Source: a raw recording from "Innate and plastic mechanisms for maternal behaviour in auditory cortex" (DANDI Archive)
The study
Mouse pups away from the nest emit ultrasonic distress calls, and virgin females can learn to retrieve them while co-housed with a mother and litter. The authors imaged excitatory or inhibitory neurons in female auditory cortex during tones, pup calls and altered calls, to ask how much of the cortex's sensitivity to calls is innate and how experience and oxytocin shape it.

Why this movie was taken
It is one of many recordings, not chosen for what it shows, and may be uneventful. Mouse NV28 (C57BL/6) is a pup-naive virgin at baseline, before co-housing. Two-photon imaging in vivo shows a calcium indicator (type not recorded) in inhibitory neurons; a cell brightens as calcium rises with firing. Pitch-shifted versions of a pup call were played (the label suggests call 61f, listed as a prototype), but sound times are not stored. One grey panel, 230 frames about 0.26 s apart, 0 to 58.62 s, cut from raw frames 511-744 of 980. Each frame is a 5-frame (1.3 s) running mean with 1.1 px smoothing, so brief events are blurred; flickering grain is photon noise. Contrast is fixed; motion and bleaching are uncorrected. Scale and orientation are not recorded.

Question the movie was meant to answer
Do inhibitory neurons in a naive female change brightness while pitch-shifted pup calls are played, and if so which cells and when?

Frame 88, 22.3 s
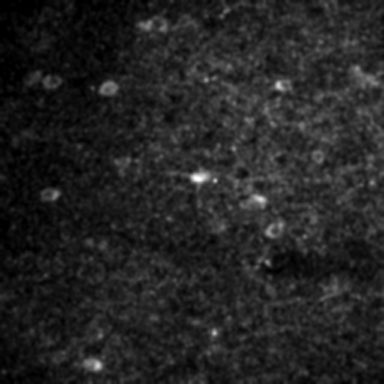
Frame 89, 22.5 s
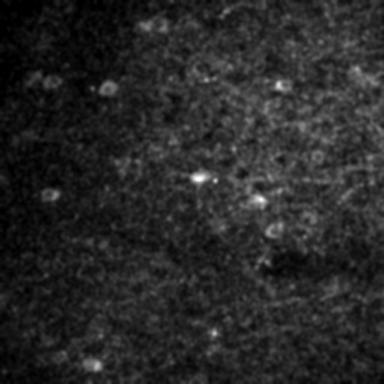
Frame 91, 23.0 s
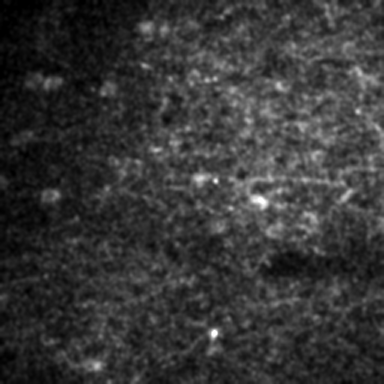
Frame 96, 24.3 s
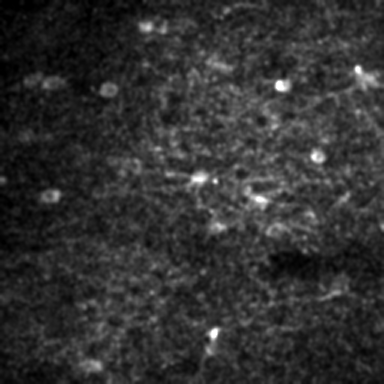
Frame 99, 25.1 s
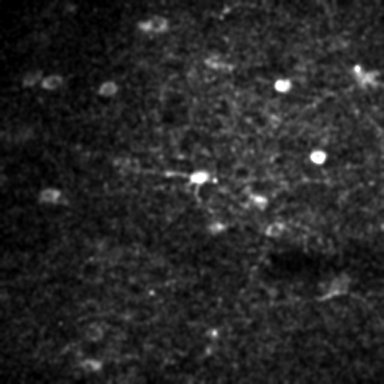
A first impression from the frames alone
Some inhibitory somata dip during the call-timed neuropil response, then rebound: possible call-evoked inhibition of interneurons. Seen: from 22.3 to about 23.6 s, while the neuropil climbs by about 80%, the long-process soma declines, the higher soma sinks almost into the background and the neuron beyond the vessel is nearly invisible. By 24.8-25.1 s the first two are at or near the display ceiling and the third is visible again. A similar sequence appears near 3.3 then 4.9 s (long-process and higher soma dip, then rise) and 13.1 then 14.1 s (confounded by a slide), and more weakly in the long-process neuron near 53.8 then 55.3 s. Established: interneuron classes inhibit one another, for example VIP cells inhibit SST cells. Inference: these cells may be suppressed by other call-driven interneurons and released afterwards, so their lag would be a rebound rather than only slow excitation. The notes describe the lag but do not treat the dip as a repeated feature. At 23 s the dip could instead be the decay of the bout that peaked near 20 s.

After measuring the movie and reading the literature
Neuron's dimming during sound tracks tissue movement
One inhibitory nerve cell in a mouse's hearing cortex dimmed and then brightened around one likely sound, but it dims at nearly every small shift of the tissue, including one at that moment, so the movie does not show that sound switched the cell off.

Tests that would settle this cannot be run here: sound times, a second colour and depth are not stored. Inhibitory neurons can be inhibited by one another, and sound-suppressed cells are established in awake auditory cortex. The proposal was that three interneurons pause during a pup call and then rebound.

Only one of the three dims. As the background rises around frame 93, the long-process soma fades from 990 to 809 raw units and returns. The higher soma is dimmest at frame 87, before the rise, and then brightens; the neuron beyond the vessel stays level and then brightens. They seem to vanish because their surroundings get bright.

That cell was already fading from a burst, and its raw decline is as fast as quiet declines. Subtracting 0.7 of the surroundings makes it steeper than nearly all quiet declines, so decay alone may not suffice. The tissue also moved by 1.1 px, and static patches confirm the direction. This cell dims at 5 of 5 slides in this movie and at 12 of 13 in what looks like the same cell in rec_15980817, and brightens at 6 of 7 and 12 of 12 returns. Away from sounds its brightness follows position beyond a circular-shift null in both movies. The slope predicts about 315 of the 359-unit fall (interval 219-545). That the cell leaves focus is my inference; movement might instead change its firing.

Some results go the other way. The return slide predicts only about 257 of the 688-unit recovery. Event 13, and frames 160 and 197 of rec_15980817, fall without a slide to explain them. With full subtraction and one slide estimate the average drop reaches p=0.025, though 0.112 with the other.

A fall followed by a rise of over 100 units each occurs at 2 of 6 probable sounds here and 3 of 11 there; the average drop is not significant at 0.7 subtraction (p=0.20 and 0.48). In all six movies, dips are rarer at background peaks than elsewhere, although dip-plus-rebound is slightly commoner at peaks in two.

A late rise remains, at 5 of 6 and 8 of 11 events, but in this movie it is not significant without subtraction (p=0.15). Late excitation would suffice.

I judge slide plus decay about 75% likely and true suppression about 8%. False dimming of interneuron signals by axial motion is published. The source paper could not be opened, so whether it plots suppressed cells is unchecked. The 1.3 s averaging of unaligned frames could itself blend slide and dip.

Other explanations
1. Decay of the earlier bout plus neuropil over-subtraction as the main cause: about 13%. For: raw slope equals matched quiet slopes; the cell was already falling from 1381 at 20.2 s to 990 at 22.3 s; ring and L2 cells also lose 50-100 units at frame 93 under full subtraction. Against: with 0.7 subtraction only 2% of matched quiet falls are as steep.
2. True call-evoked suppression with later rebound: about 8%. For: that steepness; the unexplained falls at event 13 and, in the tone movie, frames 160 and 197. Against: 2 of 6 and 3 of 11 events only; mean drop not significant; fall tracks slides.
3. Movement or arousal changing firing at the slide: cannot be separated; no behaviour stored.
4. Late or sound-offset excitation, for the later rise only, not the dip: about 50%. Main p=0.003-0.019 after subtraction and slide correction but 0.15 raw; rec_15980817 p=0.005 raw. Rises follow at 5 of 6 and 8 of 11 events.
5. Saturation or splicing: not indicated; the trough is far below the ceiling.

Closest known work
Nearest: PMC7318612 (opened, passages): axial motion with running produced false falls and rises of fluorescence in VIP interneuron synapses. Same: motion-linked dimming that imitates suppression of interneurons. Differs: synapses, visual cortex, depth and running measured. Nothing new is left beyond one further example.
PMC2214813 (opened): some neurons in unanesthetized auditory cortex are suppressed by tones. Differs: spikes, cell class not given in the passages read.
PMC6751373 (opened): movement and VIP activation suppress example auditory cortex units. Differs: electrophysiology, no calls.
PMC4460767 (opened): VIP cells preferentially inhibit SOM cells; background.
PMC10345144, PMC4641469, PMC8387235: opened, passages only, no match.

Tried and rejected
Could not be run: alignment to sound times, a calcium-independent second colour, depth estimation, subtype labelling, unsmoothed frames. These are what a suppression claim, or a proof of focus shift, needs.

Run: three somata separately with neuropil coefficients 0 to 1; registration bias from bright neuropil rejected because static left cells move the same way; template correlation as a focus test, not decisive (L2 0.98 to 0.91); slides locked to the call lattice, not significant; population dip search; slide-by-slide count, shift null and block bootstrap.

Effect of processing: each frame is a 1.3 s mean of unaligned frames, which blurs a slide with a dip and hides their order; smoothing and display contrast make a soma vanish into bright neuropil. The excerpt holds only 6 slots. A single plane cannot separate depth from firing. Periodic sounds leave few independent phases for shuffles, and several coefficients were tested without correction.

